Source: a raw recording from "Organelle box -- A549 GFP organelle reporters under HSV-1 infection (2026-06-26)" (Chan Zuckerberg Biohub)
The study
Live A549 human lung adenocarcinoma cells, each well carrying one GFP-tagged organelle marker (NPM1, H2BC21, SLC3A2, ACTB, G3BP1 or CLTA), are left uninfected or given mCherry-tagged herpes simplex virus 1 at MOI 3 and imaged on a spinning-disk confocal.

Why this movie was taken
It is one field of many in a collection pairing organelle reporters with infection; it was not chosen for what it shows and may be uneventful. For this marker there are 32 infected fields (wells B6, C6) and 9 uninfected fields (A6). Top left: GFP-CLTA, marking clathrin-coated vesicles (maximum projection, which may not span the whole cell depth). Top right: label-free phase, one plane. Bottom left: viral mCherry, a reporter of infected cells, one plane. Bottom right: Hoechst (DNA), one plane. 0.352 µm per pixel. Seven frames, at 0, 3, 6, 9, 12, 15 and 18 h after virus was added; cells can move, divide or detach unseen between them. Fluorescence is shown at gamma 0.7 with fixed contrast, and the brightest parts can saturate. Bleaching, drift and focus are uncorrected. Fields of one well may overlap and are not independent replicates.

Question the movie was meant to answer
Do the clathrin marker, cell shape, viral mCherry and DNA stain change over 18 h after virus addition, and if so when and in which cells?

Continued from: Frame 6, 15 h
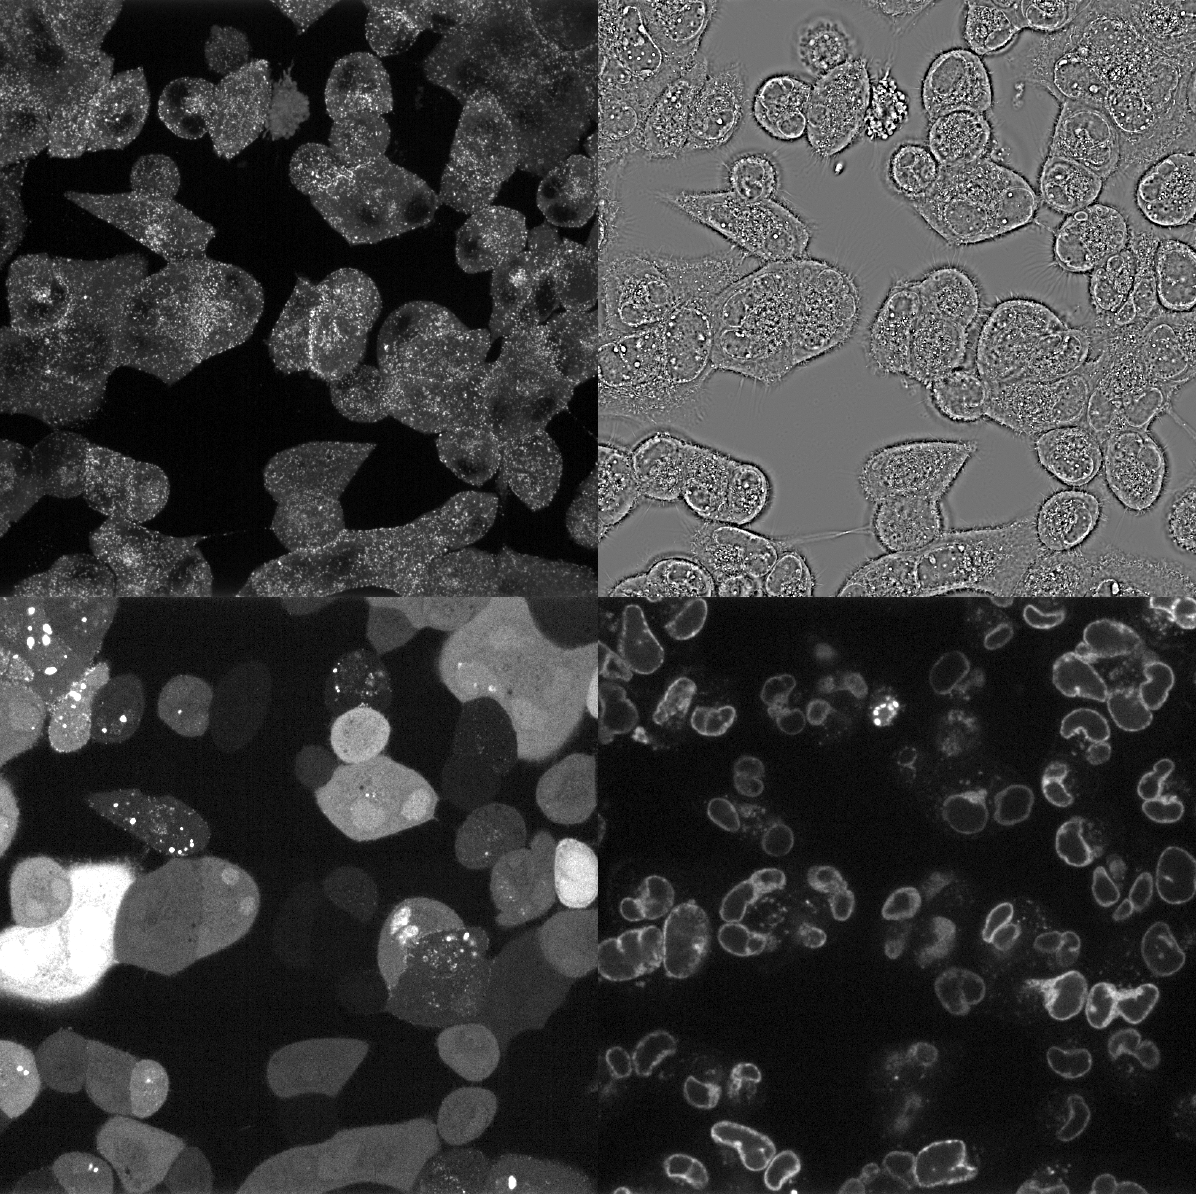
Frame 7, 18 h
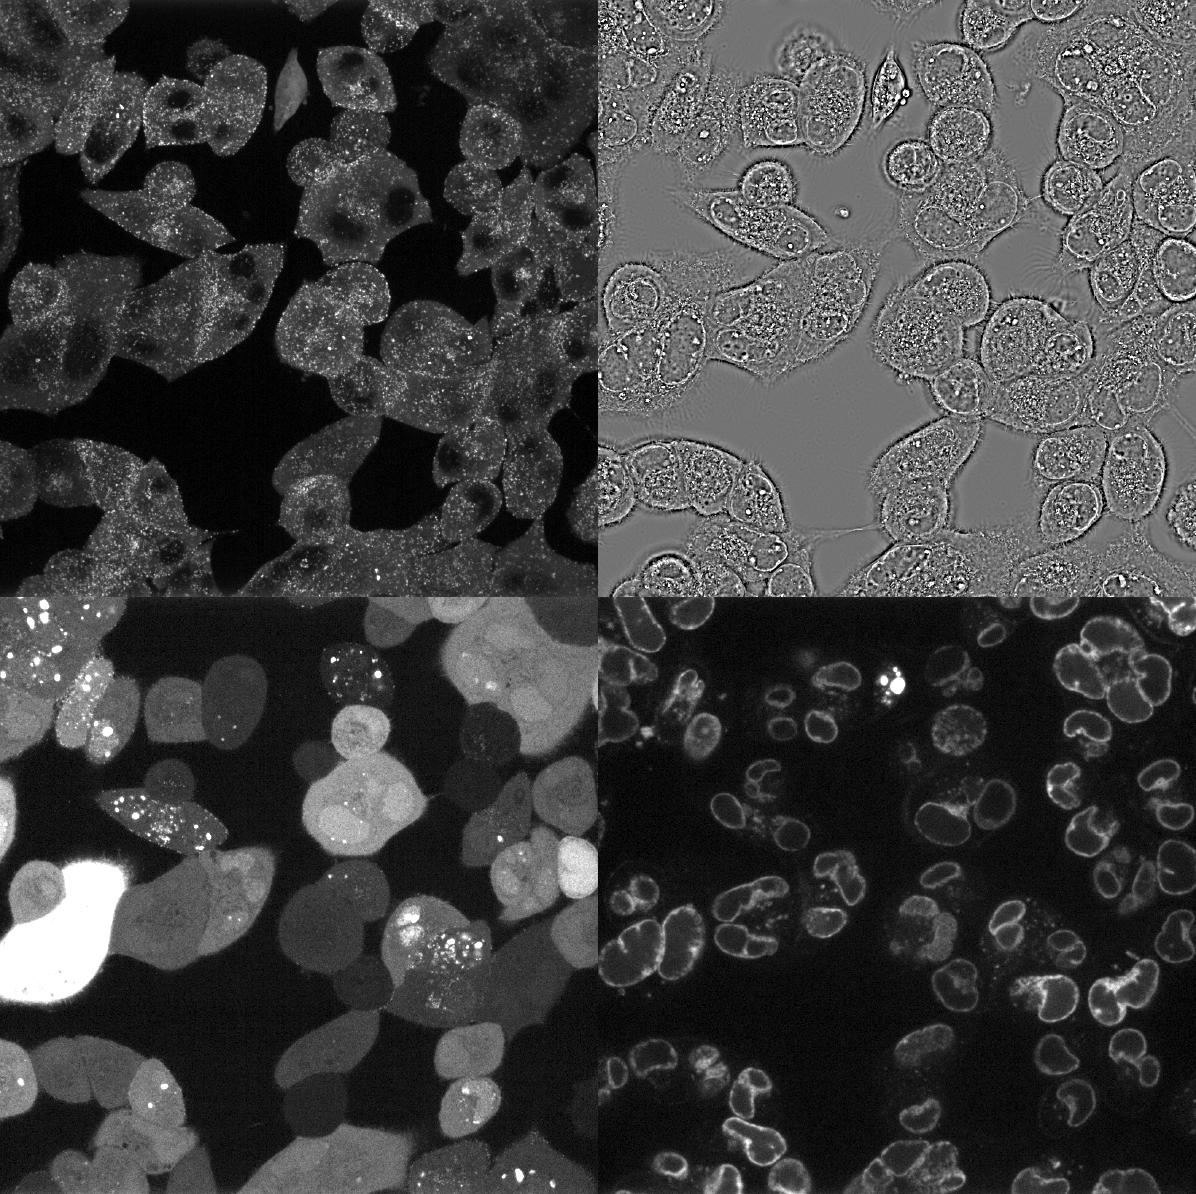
By 18 h, infection is still deepening in later-starting cells rather than destroying the sheet. The faint central pair and other weakly positive cells have brightened, while the broad and angular cells positive since 6 h have levelled off. In the spindle cell, bodies are more numerous inside the nuclear lobes, and spots outside them are now bright and dense between the lobes, over the remains of its clathrin cluster. This fits viral protein or particles gathering at trans-Golgi or endosomal membranes, but no membrane marker proves it. An elongated infected cell carries small spots along its margin, perhaps viral particles or protein at the surface, though one plane cannot distinguish release from uptake. Steps between most touching cells remain sharp.

Most nuclei are now pale with thin DNA rims, consistent with persistent chromatin displacement. Clathrin still forms puncta, but compact juxtanuclear clusters number fewer than half those at 0 h per nucleus. One angular infected cell has respread and become hazier, with few bright puncta, so rounding cannot explain that loss; thinning, redistribution or reduced assembly could.

Retraction has largely plateaued, and one cell has extended to contact a neighbouring island, so motility persists. The mCherry-negative dying cell has shrunk into a sliver with DNA collapsed into fewer, brighter clumps, strengthening the apoptosis reading without establishing its cause.

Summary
Clathrin coats bud vesicles from the plasma membrane and from the trans-Golgi and endosomes. At 0 h GFP-CLTA marked both pools, as scattered puncta and juxtanuclear clusters, in a nearly confluent A549 sheet. Cells rearranged by 3 h and retracted by 6 h, when only three showed mCherry. Reporter expression was widespread by 9 h, reached about two-thirds of cells by 12 h and over 90% by 18 h. Some cells carried diffuse signal. Others had bright foci, some within DNA-rimmed lobes, probably nuclear sites of viral replication or assembly, or aggregates of a tagged viral protein. From 6 h nuclei increasingly had pale interiors and thin DNA rims, consistent with host chromatin being displaced. Compact clathrin clusters fell by more than half while puncta kept their density, so vesicle coats probably still formed. Cell cover fell from about 95% to 64% at 12 h; retraction then plateaued, some cells respread, and one mCherry-negative cell died with apoptosis-like DNA clumps.

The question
All four readouts change. Cell shape and nuclei change by 6 h, before most cells have detectable mCherry. mCherry appears at 6 h in three cells, is widespread at 9 h and rises through 18 h, levelling off in early positives. Pale, DNA-rimmed nuclei rise from about one in seven at 6 h to half at 12 h and nearly two-thirds at 18 h. Clathrin clusters thin out most clearly by 12 h, in spread as well as rounded cells. Two other infected fields, from both wells, retract, gain rimmed nuclei and lose clusters similarly. Three uninfected fields did the opposite or stayed steady: cells spread to fill gaps, nuclei stayed filled and nearly every nucleus kept a cluster. This links the changes to infection and makes bleaching or handling poor explanations. The controls come from one well and started sparser, and three-hour gaps obscure cell identity, so the link is strong at field level but weaker for single cells, and no mechanism is shown. In other work the viral protein ICP0 dismantles microtubules (PMC2882321), which could loosen both Golgi clusters and cell shape, but nothing here reports microtubules.

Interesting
1. The spindle cell's foci began inside its nuclear lobes at 12 h. By 15–18 h large bodies remained there, while smaller spots gathered between the lobes, over its loosening clathrin cluster. A tagged viral protein moving from nucleus to trans-Golgi or endosomal wrapping sites would look like this; aggregates, or a mixed virus stock producing diffuse and punctate cells, are alternatives. Confidence in the pattern is high, in the cause low. Staining for capsid, ICP8 and TGN46 would test this.

2. Early onset did not predict final output: the body saturated at 15 h arose from weakly positive cells at 9 h, brightened about eightfold by 12 h and overtook the broad early positive. Its even signal spans two nuclei, so fusion or a binucleate cell could contribute, as could genome dose or host state. Confidence is moderate, given the tracking gaps. Frequent imaging with a membrane marker and labelled genomes would test this.

3. Retraction preceded visible mCherry and partly reversed in infected cells by 15–18 h, yet uninfected cells only spread. Early viral gene products or signals from infected cells could cause it, with adhesion later recovering. Confidence is high for the timing and the link to infected wells, low for the mechanism. UV-inactivated virus, density-matched mock wells and ICP4 staining would separate these.

